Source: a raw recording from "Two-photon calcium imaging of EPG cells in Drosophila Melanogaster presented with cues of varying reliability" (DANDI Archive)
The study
The authors image EPG (head-direction) neurons in head-fixed flies walking on an air-supported ball, with a visual stripe and/or wind as direction cues, and ask how cue reliability shapes the heading signal and how cues are combined and learned.

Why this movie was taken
It is one of many recordings across flies and cue conditions. Here an adult female (fly 41, 60D05/GCaMP7f) has a bright stripe and wind together, both in closed loop (moving with her own turns). GCaMP7f brightens with calcium. EPG axons tile the protocerebral bridge, which runs across the frame; each half maps all directions. Top: fluorescence, mean of 12 planes. Bottom: same view, rise above each pixel's 20th percentile; leftover brain movement also shows. The clip has 183 frames, 0 to 59.49 s, about 0.33 s apart, each averaging three volumes; motion-corrected in plane, smoothed, fixed contrast, rotated, possibly mirrored. Averaging planes hides depth. Scale not recorded. Ball heading: nearly constant until about 6 s, then turning mostly one way, about 1120 degrees in total by 58.5 s. It was the stretch with most turning among three random ones and may be uneventful.

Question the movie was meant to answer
How, if at all, does EPG activity across the bridge relate to the fly's heading when both cues are present?

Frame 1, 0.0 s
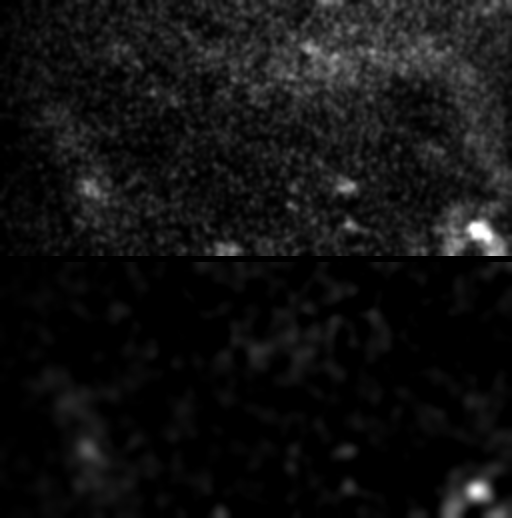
The cells being filmed are EPG neurons of the central complex, the fly's internal compass. Their dendrites tile the ring-shaped ellipsoid body, and their axons enter the glomeruli of the protocerebral bridge seen here, where each half repeats the full map of directions. In other work, mutual excitation and broad inhibition confine activity to one local bump on the ring, which appears in the bridge as one bump per half. Turning signals shift the bump, while visual and wind inputs reaching EPG cells through ring neurons anchor it. With stripe and wind both following the fly's turns, the experiment asks whether the bump tracks heading.

The fly holds nearly the same heading now, so a stable pattern is expected. Resting GCaMP7f signal faintly outlines the arched bridge, and calcium is raised most in a compact spot near one lateral end, more weakly near the opposite end, with only a faint rise toward the middle. Because the medial and lateral ends of each half encode neighbouring directions, this could be a bump straddling that seam. The strongest spot could instead be a cell body or neurite outside the bridge, since depth is averaged; whether it moves when she turns will help decide.

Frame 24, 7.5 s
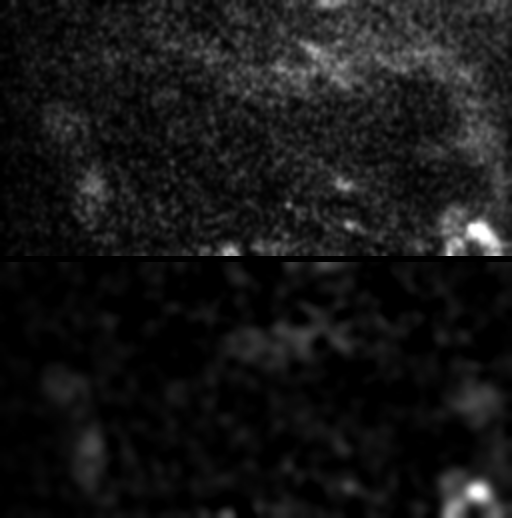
While the fly holds her heading, the EPG population keeps roughly the same pattern: weak calcium near the middle of the bridge and along one lateral arm. This is what a bump held in place by recurrent excitation and steady stripe and wind input would do. Around the start of turning, by 6.2 to 7.5 s, axons in the opposite lateral arm brighten into a diffuse patch, the medial signal strengthens, and the first arm shows a second patch nearer the midline. Asymmetric turning input is probably beginning to move the bump, but the earlier patches persist and the changes are small, so a general rise in EPG activity or slight brain movement could also explain them. No clear bump displacement is visible yet.

The brightest spot stays fixed and sits against a ring with a dark centre, as expected of cytosolic GCaMP excluded from a nucleus. It is therefore more likely a cell body or neurite than the bump suggested earlier.

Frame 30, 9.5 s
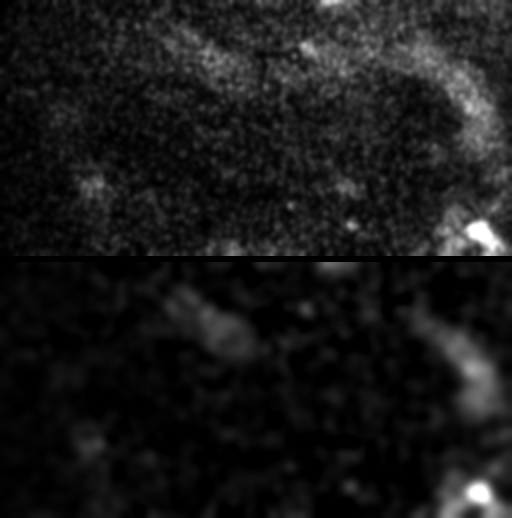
The EPG bump now appears to move. Until about 8.5 s the axons keep weak calcium near the midline and in both lateral arms, as expected of a bump straddling the seam of the map. From 8.8 s, calcium rises in the lateral arm beside the bright cell body and by 9.5 s extends along it toward the midline. In the other half, activity leaves the midline and forms a patch farther out, while that half's lateral patch fades.

The two patches thus shift the same way across the bridge, inward in one half and outward in the other, as one rotating bump should when mapped twice. Brain movement would not raise and lower these regions selectively, and the cell body stays put, so the general-rise or movement explanations are weakened. Turning-related input through PEN neurons is probably driving the shift, with the stripe and wind correcting it. The stronger calcium may reflect turning, but the frames do not show her speed.

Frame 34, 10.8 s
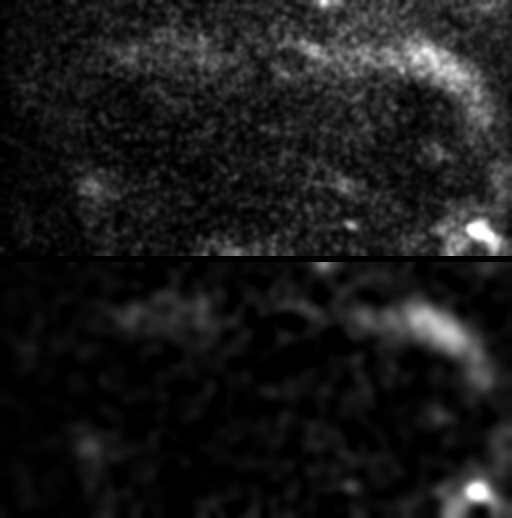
The EPG bump pauses, then advances again in the direction it had begun to move. From 9.5 to 10.1 s, activity stays in the outer part of the arm beside the bright cell body and weakens slightly. By 10.5 s calcium spreads toward the midline, and at 10.8 s the peak lies clearly farther inward and is the strongest so far, while the outermost axons fade. In the other half, the weaker patch spreads and shifts outward. Both halves step together, by about 50 degrees of the map within a third of a second, which strengthens the reading of one rotating heading bump.

PEN input probably excites EPG cells ahead of the peak, and broad inhibition quiets those behind. Her heading, sampled every 1.5 s, advances steadily at about 26 to 37 degrees per second with no sign of a matching pause and surge, so the step may come from the network or from uneven sampling of glomeruli rather than from an uneven turn. In other work, EPG activity rises with turning speed (PMC9729112), but she turns no faster here, so a better labelled or better imaged glomerulus is a likelier cause of the brightening. The two halves also differ in strength, perhaps through uneven expression or imaging depth. Bump and heading have each moved roughly 120 to 150 degrees since the start, so the bump is following her turn.

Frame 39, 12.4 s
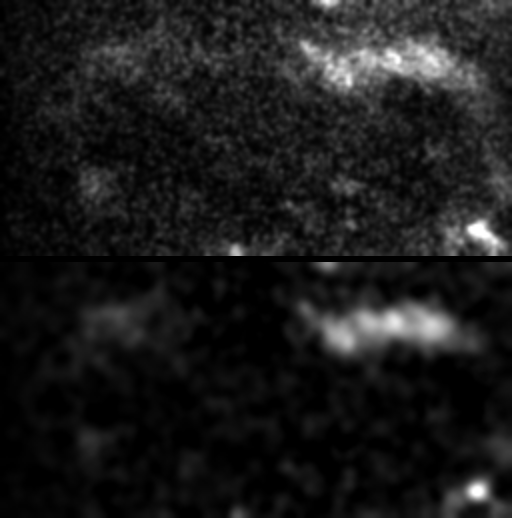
The EPG bump keeps travelling in the same direction, now more by recruiting axons ahead than by moving as a compact peak. Through 11.4 s the peak creeps inward along the stronger arm while the outermost axons dim. From 11.8 s calcium rises closer to the midline, and by 12.4 s the medial axons are nearly as active as those behind, leaving a broad, lumpy band whose lumps probably reflect neighbouring glomeruli. In the other half, the faint patch moves outward, clearest at 12.4 s, keeping the matched rotation.

PEN drive probably recruits the leading EPG cells faster than the trailing signal fades. GCaMP7f decay and averaging of three volumes would widen a moving bump, although competition between slightly different stripe, wind and self-motion estimates could also do so. If she keeps turning this way, the map predicts that activity will reach the midline and reappear at this arm's outer end.

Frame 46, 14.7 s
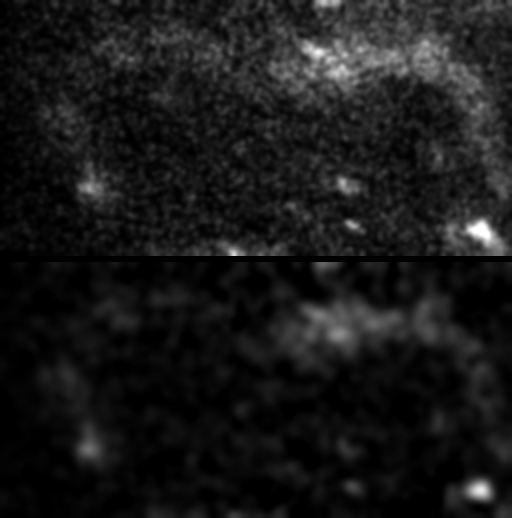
The EPG bump completes its inward sweep along the stronger arm, then weakens and broadens as it nears the seam of the map. Through 13.1 s axons along this arm share the activity. By 13.7 to 14.1 s the peak is in the medial axons while the outer ones fade, so the earlier broad band was at least partly a transition between positions. In the other half, the faint patch moves down the lateral arm, and the spot at its end brightens by 14.7 s, keeping the matched rotation.

From 14.4 s the medial peak dims, and weak calcium extends down the stronger half's outer arm. This partly fits the predicted wrap-around, but no distinct new peak has formed there. Inhibition and calcium decay are probably quieting the old position while PEN input recruits cells across the seam. The ball heading advances at about 55 to 60 degrees per second here, faster than before, so the drop is not explained by slower turning. Weaker labelling of medial and outermost glomeruli, or a fast-moving bump blurred over several glomeruli, fits better.

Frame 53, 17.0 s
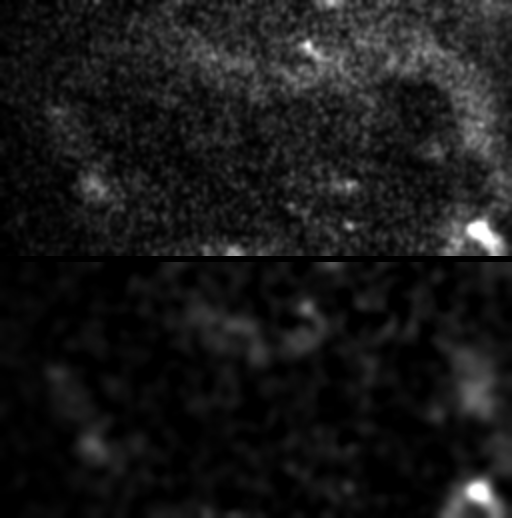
The EPG bump now wraps across the seam of the heading map, as the earlier notes predicted. Through 15.4 s calcium still runs as a broad band along the stronger arm, but by 15.7 s it has split, with one patch in the medial axons and a new one low in the outer arm. By 17.0 s the outer patch is distinct while the axons between are nearly dark, so activity has jumped rather than slid back. In the other half, medial axons brighten from 16.3 s, although the spot at its lateral end persists and may not be entirely bump signal.

On the ellipsoid body ring these ends are neighbours, so PEN drive probably just pushes one bump onward. The pattern resembles that near 9 s. Since the recording began the bump has moved through about one full circuit and 35 degrees, and the ball heading reaches about 390 degrees, so the bump has kept pace with her turning over this first circuit. The soma ring beside the outer arm also brightens from 16.3 s, perhaps because that EPG cell shares this direction, although brain movement could mimic this.

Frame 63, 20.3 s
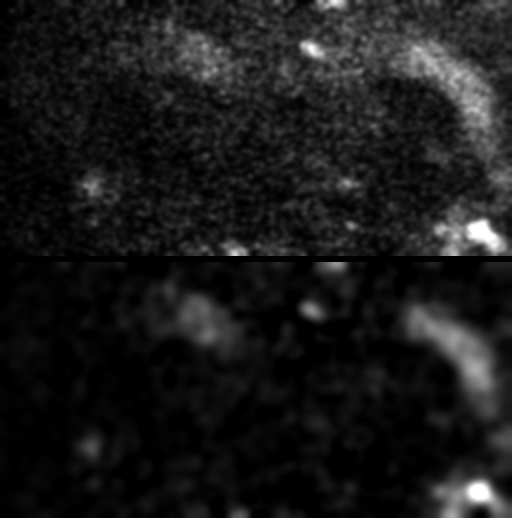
The EPG bump pauses just past the seam, then starts a second sweep in the same direction. Through 18.0 s calcium stays weak, low in the stronger outer arm and in the medial axons of the other half. From 18.6 s the outer arm brightens, and by 20.3 s activity reaches well inward along it. In the other half, the medial axons go quiet while a stronger patch forms farther out. This matched shift repeats the one near 9.5 to 10.8 s, so the bump has completed about one circuit in 10 s.

Her average turning, about 21 degrees per second, would take about 17 s per circuit, so she probably turned faster than average here, unless the bump moves more than her heading does. Renewed PEN drive probably explains both advance and brightening. The small spot beside the midline stays bright as its neighbours darken, and the far lateral spot fades but persists; both are probably partly neurites or cell bodies rather than bump.

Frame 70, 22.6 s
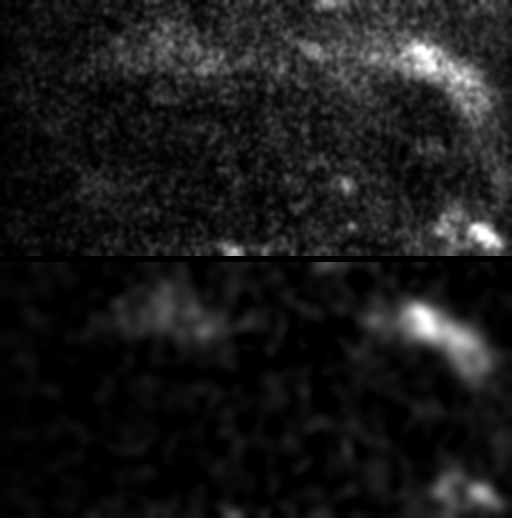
The EPG bump holds its place for about two seconds, then steps inward, repeating the hold-then-advance of the first circuit. Until 22.2 s calcium stays spread along the outer and middle stronger arm, dipping near 21.9 s. By 22.6 s the peak is suddenly brighter and farther toward the midline while the outermost axons dim. In the other half, the patch spreads outward, a weaker but matching shift. The step covers about 45 degrees of the map in under a second, yet her heading gains only about 20 degrees between 21 and 22.5 s. No burst of turning is therefore evident, and the step falls at the same map position as the one near 10.8 s. The network may hold and then jump here, with PEN input exciting EPG cells ahead while inhibition quiets those behind, or these glomeruli may be unevenly sampled. The peak was last here near 10.8 s, so this circuit took roughly 12 s, during which her heading also turned close to 360 degrees.

The far lateral spot fades almost to baseline and the spot beside the midline dims, so both may carry direction-tuned signal after all. The bright cell body also begins to dim as the bump leaves the outer arm, consistent with an EPG cell tuned to that direction, although slight brain movement in depth could contribute.

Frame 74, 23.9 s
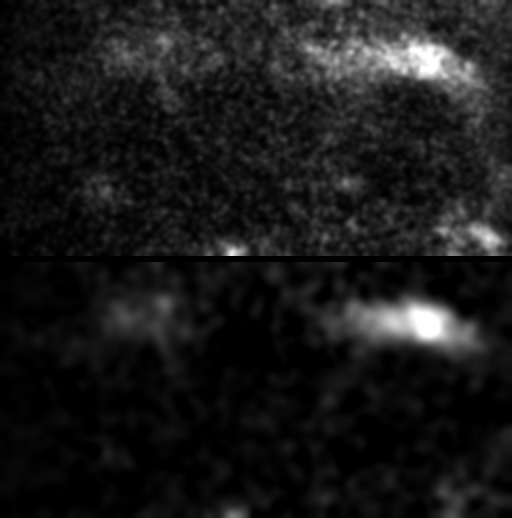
The EPG bump moves on toward the midline by gaining axons ahead and losing them behind, while its brightest point stays almost where it was. By 22.9 s the outer axons of the stronger arm are dimming, and from 23.2 to 23.9 s calcium rises steadily in more medial axons, so the centre of activity shifts although the peak does not. In the other half, the faint patch loses its medial part and now lies farther out, keeping the matched rotation.

PEN drive is probably recruiting the leading EPG cells while inhibition and calcium decay silence the trailing ones. The peak may look fixed because that glomerulus is more strongly labelled or better imaged, so its brightness alone is a poor guide to bump position. A similar spread occurred near 12.4 s, again about 12 s per circuit.

The soma ring and its bright neighbour fade further as the outer axons quiet, which strengthens the idea that they share that direction, although movement in depth remains possible.

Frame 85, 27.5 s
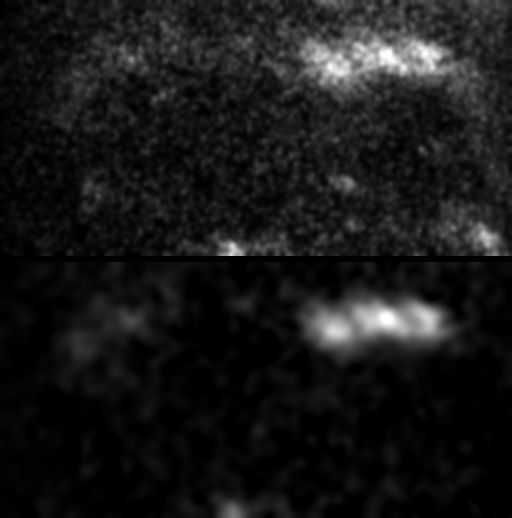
The EPG bump briefly reverses, then resumes its inward travel. From 24.5 to 25.5 s the medial axons of the stronger arm dim while calcium rises again in the outer axons, and the other half's patch extends back toward the midline. The matched backward shift argues for real bump movement rather than uneven decay. By 26.8 s the outer axons fade as medial ones brighten, and by 27.5 s three lumps, probably neighbouring glomeruli, share the activity while the other half's faint patch moves outward.

She does turn back at this moment: the ball heading falls by about 16 degrees between 24 and 25.5 s, then advances again. The reversal therefore follows her movement, probably because the opposite PEN population pulled the bump. The bump slips back about 35 degrees, more than she turned, after running roughly 50 degrees ahead, so stripe and wind input may also have corrected an overshoot, unless uneven glomeruli exaggerate its position here. The brightest point hardly moved until after 26 s, supporting stronger labelling or better imaging there. A similar spread occurred near 13.1 s, so this circuit took about 14 s, lengthened by the reversal. The soma ring does not clearly rebrighten during it, leaving its shared tuning unsettled.

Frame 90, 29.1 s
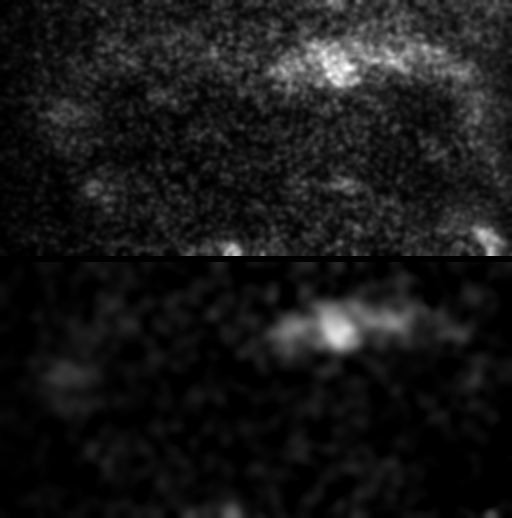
The EPG bump finishes its inward sweep along the stronger arm and starts to fade near the seam of the map, as it did in the first circuit. At 27.8 to 28.1 s middle and medial axons are about equally active. By 28.4 s the medial ones dominate while those behind dim, and by 29.1 s activity reaches still closer to the midline. In the other half, the faint patch leaves the top of the arch and moves down the lateral arm, keeping the matched rotation.

The fly is now turning at about 65 to 75 degrees per second, the fastest so far, so PEN drive is probably strong and still pushing the bump onward while inhibition and calcium decay quiet the trailing cells. Dimming at the same map position twice, both times during fast turning, favours weaker labelling or imaging of the seam glomeruli and argues against a slowdown as the cause. The peak was last here near 13.7 to 14.1 s, making this circuit about 15 s, reversal included. The outer arm is only faintly visible, so wrap-around has not clearly begun.

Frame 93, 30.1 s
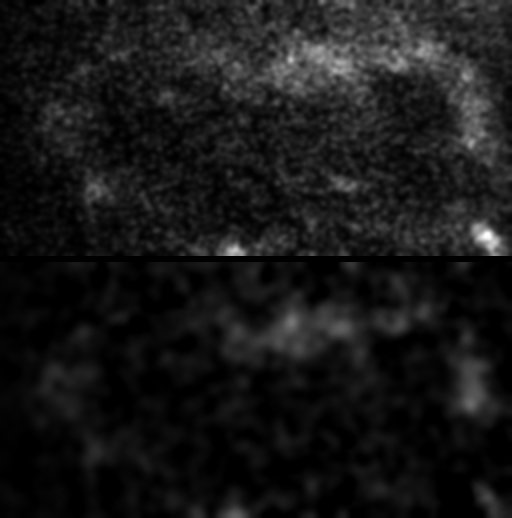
The EPG bump crosses the seam of the heading map a second time, again by handing activity across rather than sliding back. From 29.1 to 29.7 s the medial peak of the stronger arm dims in steps, while a faint patch appears low in the outer arm at 29.4 s. By 30.1 s that patch is about as active as the remaining medial axons, and the stretch between them is only weakly active. Weak calcium also reaches the midline and perhaps the other half's medial axons, whose lateral patch fades.

PEN drive is probably recruiting cells just across the seam on the ring while inhibition and calcium decay quiet those behind. Activity shared between both ends of the map would lower the peak, adding to the weaker-labelling explanation. The same split appeared near 15.7 s, so this circuit took about 14 s. The bright cell body rises slightly as the outer arm activates, modestly supporting shared tuning, though movement in depth remains possible.

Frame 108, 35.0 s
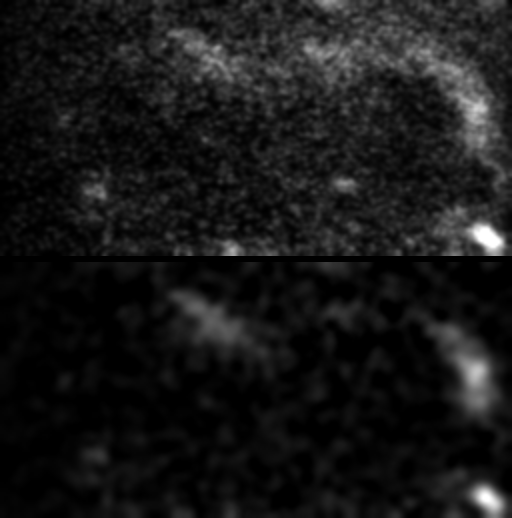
The EPG bump lingers at the seam of the heading map for about 2.5 seconds, then begins a third sweep in the same direction. Through 32.7 s weak calcium is shared among the medial axons around the midline and the low outer part of the stronger arm, with no clear peak. From 33.3 s the outer arm brightens and activity spreads inward along it. By 35.0 s its peak is distinct, the stronger half's medial axons have nearly gone quiet, and the other half's patch has left the midline for a position farther out.

Her heading pauses too, hardly changing from 30 to 31.5 s and then advancing at only about 13 degrees per second, so the bump waits when she stops turning and leaves the seam as PEN input resumes. The rest of the lingering fits this slow turn. A similar stage came near 19 s, so this circuit took about 16 s, over which her heading turned about 355 degrees. Bump and heading thus agree after two circuits.

The bright cell body brightens in two phases, with the outer arm's first activation by 30.7 s and again as the arm's peak forms, which further supports shared tuning, although movement in depth remains possible.

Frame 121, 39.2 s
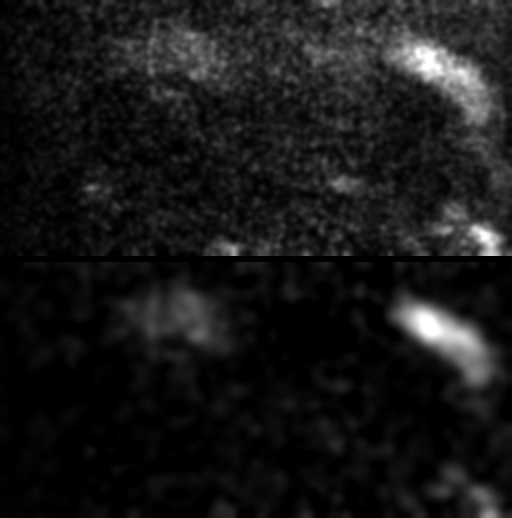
The EPG bump hovers on the outer stronger arm for about four seconds, then steps sharply inward, a third hold-then-advance. Through 37.3 s activity creeps toward the midline. By 37.9 to 38.6 s the leading axons dim and the outermost ones regain calcium. At 39.2 s the peak is suddenly farther inward and much brighter. The other half's faint patch drifts outward, slips back, then moves out again, so this is one bump wavering; the small spot below the bridge stays put, arguing against brain shift.

Her heading creeps on at only about 9 to 18 degrees per second through this time, which explains the hovering. The samples, 1.5 s apart, show neither a turn back at the slip nor a surge at the step, though a brief wobble could fall between them. The step is about 40 degrees of the map and falls where the bump also stepped near 10.8 and 22.6 s, suggesting a place where the network moves in jumps or where glomeruli are unevenly sampled. The peak was last here near 22.6 s, making this circuit about 17 s. Brightening at this map position in every circuit, now while she turns slowly, favours strong labelling or good imaging there over turning speed.

The bright cell body dims slightly near 36.3 s as the outer arm also weakens, recovers a little during the slip back, and so remains consistent with shared tuning.

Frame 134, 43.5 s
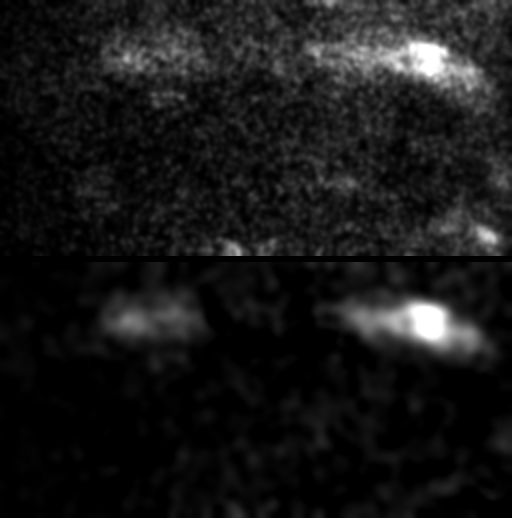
The EPG bump does not hold its inward step: it slips partly back for about two seconds, then moves on more decisively. From 39.9 to 41.2 s the peak dims and calcium spreads back over the outer axons of the stronger arm in lumps that are probably neighbouring glomeruli, while the other half's faint patch shifts slightly toward the midline. From 42.2 s the inner peak rebuilds and the outermost axons go quiet. By 43.5 s activity extends well toward the midline, and the other half's patch has moved outward.

The slip goes with a real turn back: her heading drops about 18 degrees between 39 and 40.5 s, then advances at about 16 degrees per second, so PEN input probably pulled the bump back and then on. The advance is larger than her turn, however: the bump gains about 60 degrees from 41.5 to 43.5 s while her heading gains about 30, so the bump begins to run ahead. The earlier step at 39.2 s was therefore a brief advance within the hovering, not its end. The bump last spread this way near 23.9 s, so this circuit took almost 20 s, against about 12 s before. Her heading turned close to 360 degrees in that time, so the uneven circuits do reflect variable turning.

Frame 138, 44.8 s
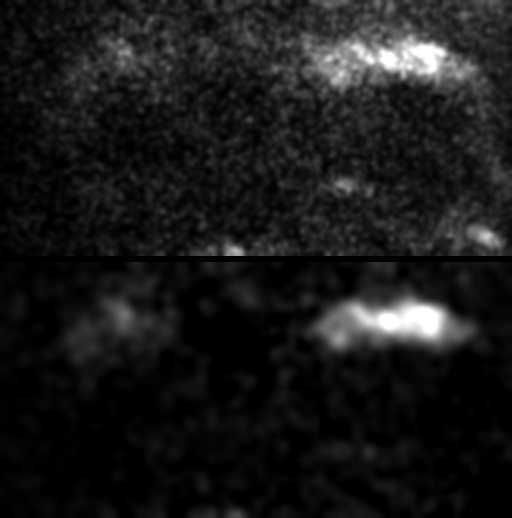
The EPG bump keeps moving inward along the stronger arm, again by gaining axons ahead faster than it loses those behind. By 43.8 s calcium has risen sharply in axons medial to the peak while the outermost axons dim. By 44.8 s a lumpy band, probably neighbouring glomeruli, reaches almost to this arm's medial end. In the other half, the patch loses its medial part, weakens and extends down the lateral arm, so both copies of the map still shift together.

Leading EPG cells are being recruited, but not by a sustained turn: her heading advances only about 10 degrees while the bump moves about 45, so the bump now runs roughly 80 degrees ahead of her heading. Internal drive beyond her actual turning, or a cue mismatch that the network has not yet corrected, could produce this. So could uneven glomeruli, since the bump also led by about 50 to 60 degrees at this map position in the earlier circuits. Slow calcium and GCaMP7f decay probably help keep the trailing glomerulus bright; it was also the brightest through similar spreads before, supporting stronger labelling or better imaging there. The signal is near its strongest while she turns slowly, so turning speed does not explain it.

The band last looked like this near 27.5 s, making this circuit about 17 s, during which her heading turned only about 315 degrees.

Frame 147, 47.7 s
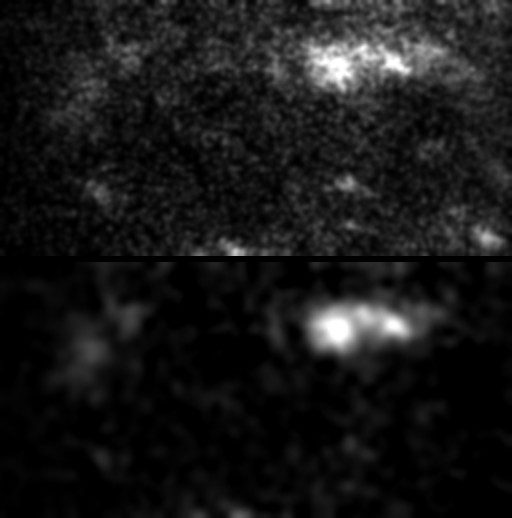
The EPG bump holds for about 1.5 seconds, then completes its step toward the midline. Until 46.4 s three lumps along the stronger arm, probably neighbouring glomeruli, share calcium. The balance wavers slightly outward at 45.8 s, when the other half's patch also extends a little toward the midline. From 46.7 s the medial lump catches up while the outer one dims, and by 47.7 s the medial lump dominates. The other half's patch has meanwhile moved down the lateral arm, so both map copies shift together again.

She probably slowed, then turned on, with PEN input exciting the leading cells while inhibition and calcium decay quieted the trailing ones. The formerly brightest outer glomerulus now fades clearly, so labelling alone did not keep it bright. A faint spot low in that other half reappears from 46.7 s, as it did near 14.7 s, supporting direction tuning. The medial lump last dominated near 28.4 s, so this circuit took about 19 s, stretched by the hovering near 40 s.

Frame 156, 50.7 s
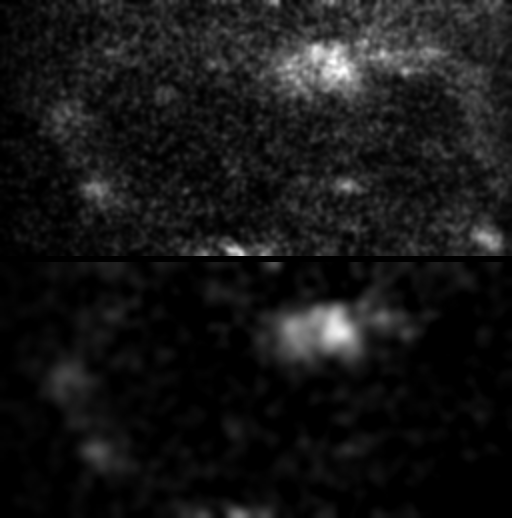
The EPG bump stalls for about two seconds, then steps on toward the seam of the map. From 48.4 to 49.7 s the medial lump still leads along the stronger arm and the outer axons stay active, while the other half's faint patch spreads back toward the top of the arch, suggesting a slight backward waver. By 50.3 s the outer axons fade and calcium reaches closer to the midline. The other half's patch drops down the lateral arm and the spot at its end brightens, as near 14.7 s, further supporting direction tuning there.

She probably slowed, then turned on, with PEN input recruiting leading cells. The medial lump dims by 49.7 s, before the step, so weak labelling at the seam cannot be the whole reason for dimming here; slower turning or activity spread over more cells probably contributes. The bump was last here near 29.1 s, making this circuit about 21 s. The outer stronger arm shows no clear rise, so wrap-around has not begun.

